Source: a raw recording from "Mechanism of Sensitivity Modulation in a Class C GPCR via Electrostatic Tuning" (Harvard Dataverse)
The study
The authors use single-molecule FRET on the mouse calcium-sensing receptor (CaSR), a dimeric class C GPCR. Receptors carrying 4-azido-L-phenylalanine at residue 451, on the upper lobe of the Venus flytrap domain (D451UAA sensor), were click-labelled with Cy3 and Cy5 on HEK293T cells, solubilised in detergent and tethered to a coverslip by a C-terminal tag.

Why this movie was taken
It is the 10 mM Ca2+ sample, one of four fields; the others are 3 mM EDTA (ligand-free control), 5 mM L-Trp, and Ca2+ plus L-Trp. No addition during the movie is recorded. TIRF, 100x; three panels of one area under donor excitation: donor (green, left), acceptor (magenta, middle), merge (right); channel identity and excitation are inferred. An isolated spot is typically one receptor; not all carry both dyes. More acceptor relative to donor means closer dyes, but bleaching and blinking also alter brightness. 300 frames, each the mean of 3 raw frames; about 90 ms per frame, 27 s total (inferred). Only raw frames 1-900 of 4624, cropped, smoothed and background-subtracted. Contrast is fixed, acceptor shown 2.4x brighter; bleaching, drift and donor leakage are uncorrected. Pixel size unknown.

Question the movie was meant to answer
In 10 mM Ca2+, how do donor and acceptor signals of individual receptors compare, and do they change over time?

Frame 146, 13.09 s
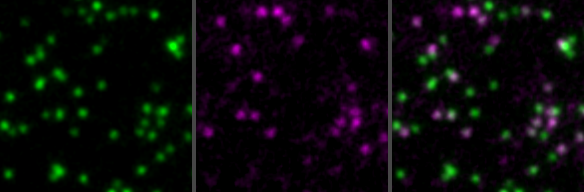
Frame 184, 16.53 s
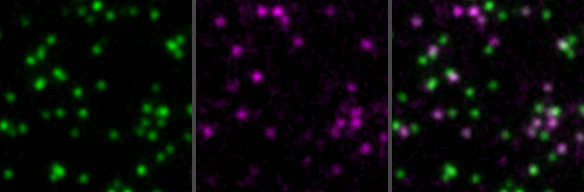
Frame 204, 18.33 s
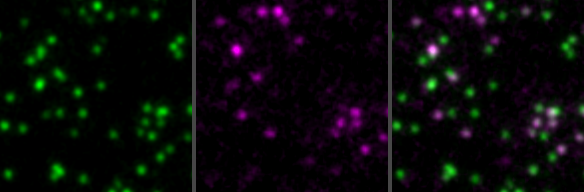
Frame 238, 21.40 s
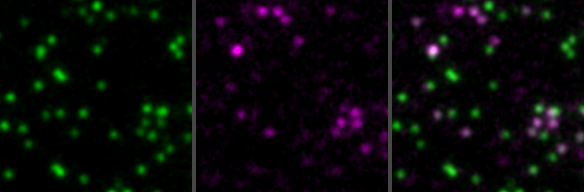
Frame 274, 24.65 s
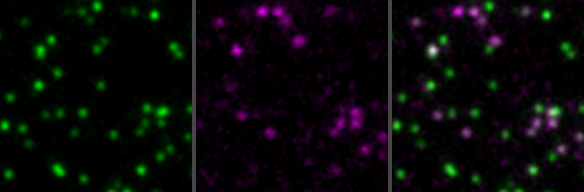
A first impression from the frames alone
A long dim state in which the donor falls more than the acceptor, then full recovery and single-step loss of FRET. Seen: at about 11.8 s Cy3 drops about 70% and acceptor by nearly half. This lasts about 13 s, then both return together near 24.5 s. By 25 s the acceptor collapses while Cy3 nearly doubles. Known: lower Cy3 quantum yield alone shortens the transfer range, so acceptor should fall at least as much as donor, and simple Cy3 blinking should remove both in proportion. Inference: the dim state looks more acceptor-rich, so it may combine weaker Cy3 excitation (a reoriented or trapped dye) with more efficient transfer. Alternatives are a change in lobe packing that also traps the dye, or two donors feeding one Cy5. The recovered ratio suggests the lobe geometry survived the dim period.

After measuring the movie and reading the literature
A dimmed donor dye, probably not receptor movement
One labelled receptor out of the many in the field went dim for about 12.6 seconds and then recovered, most simply because its donor dye entered a dim state, while more than half of its apparent gain in energy transfer comes from stray acceptor-channel light that does not depend on the donor.

What cannot be tested comes first: alternating or polarised excitation, dye lifetime and the raw frames up to the final Cy3 bleach are not in this material, so the cause of the dim state is inferred. This is one molecule and one episode.

The event is real. In 10 mM Ca2+ a receptor carrying both dyes drops within one frame at frame 132: Cy3 falls 67%, acceptor 43%. It stays dim for 140 frames, recovers in one frame to the former levels, and about 0.5 s later loses its acceptor while Cy3 rises to 139. Its neighbour stays constant.

One donor is likely: 14 of 15 complete losses in donor-only spots of this movie are 100-170 units. A similar spot at (40,51) probably holds two.

Is the dim state richer in acceptor? Raw transfer rises from 0.48 to 0.62. But while the donor nearly vanishes for four frames, acceptor light remains; after acceptor loss 14% of donor brightness persists, against 2-11% in 21 events; and the acceptor centroid slides sideways as the receptor dims. A joint spatial fit places a fixed source of 51 units about two display pixels away. Removing it leaves 0.41 to 0.47, a rise of 0.061. That goes against my first view that transfer is unchanged. The fit gave the target no donor leak, which is unrealistic, so its narrow interval is not trustworthy; direct Cy5 excitation could remove the rest. I therefore claim that more than half of the rise is background, not all.

Does dimming need FRET? Reversible partial dimming occurs in 11 of 105 donor-only spots, 6 at single-Cy3 brightness; checked examples fall to 0.46 and about 0.47. Against this, their longest unbroken run is 23 frames, far shorter than the target. A single Cy3 on DNA changes brightness up to 2.5-fold (PMC6265455), but by a route that should lower transfer, which is not seen here. Weaker absorption or unresolved blinking is left as inference; the correlation test is only suggestive.

Processing: each frame averages three raw frames and is smoothed, aligned, enlarged and background-subtracted. Averaging could turn fast blinking into a false intermediate level, but cannot make a 140-frame step in one spot beside a steady neighbour. Smoothing mixes neighbours, hence the two-source fits. The excerpt hides the last Cy3 step.

The source paper keeps only traces with stable total intensity and no blinking, so this one would be discarded. It is a caution about dim donors, not evidence of lobe movement.

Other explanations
1. Pure loss of Cy3 quantum yield. It shortens R0, so A/Cy3 should fall to about 0.4 of its value. It would need a donor-independent offset near 91 A units; blink 95% limit 76, joint fit 51 (arithmetic mine). About 0.05. The first reader's argument holds here.
2. Reoriented or trapped Cy3 with weaker excitation and a real modest rise in transfer, or a lobe-packing change (first reader). For: the remaining rise of 0.061 in the joint fit and about 0.07-0.10 at offsets 29-43; long dwell unlike the donor-only spots; exact recovery. Against: the rise falls to about 0.03 or less at offsets 57-65. About 0.2 in total, of which lobe movement is a small part.
3. Two donors feeding one Cy5, or overlapping receptors, one donor going dark. For: a second weak acceptor-channel source lies about 2 display pixels away; spot (40,51) shows such a pattern (220/108 to 134/63); the Cy3 bleach of the target lies outside the excerpt, so its donor count is inferred. Against: final level 139 matches one Cy3 step. About 0.08.
4. Neighbour bleed-through, drift, focus, saturation: not supported, since the neighbour is steady and the target's fitted levels are below 255. About 0.02.

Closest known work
Nearest opened: PMC6265455 (passages): one immobilised Cy3 on DNA switches between two emissive levels differing up to about 2.5-fold, without acceptor, each level averaging fast bright/dark isomer exchange. Same: size of the step (here 2.2-2.8-fold) and no need for FRET. Differs: DNA stacking with a lifetime change, which would lower E; here E does not fall. What is left as new: only a protein-attached case lasting 12.6 s with unchanged or slightly higher E, n = 1.
PMC4027219 (passages): Cy3 trans/cis isomerisation and triplet blinking in Cy3/Cy5 pairs. Differs: no long partial dim state in the passages read.
PMC11239528 (passages): triplet dark states bias apparent Cy3-Cy5 E. Differs: no seconds-long dim level in the passages read.
PMC9033857 (source, opened in part): excludes such traces.
PMC5438121 (search result only, not opened): FRET shifts without conformational change. PMC10413646 (not opened): mGlu2 smFRET with click labelling.

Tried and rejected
Single-spot reading without neighbour: replaced by two-source fits. Two equal donors: disfavoured by 14 of 15 Cy3 steps. All residual acceptor as ordinary leak: rejected (14% of donor against 2-11% in 21 events, and displaced). All of it as direct Cy5 excitation: about 14 A units elsewhere and not displaced, so too small. Claim that E is unchanged: weakened, since the joint fit leaves +0.061. Fast blinking from donor-acceptor correlation: only suggestive. Ordinary Cy3 dim dwell of 12.6 s in donor-only spots: looked for, not found as an unbroken run (longest 23 frames). The last literature search was refused, so the print search is incomplete.

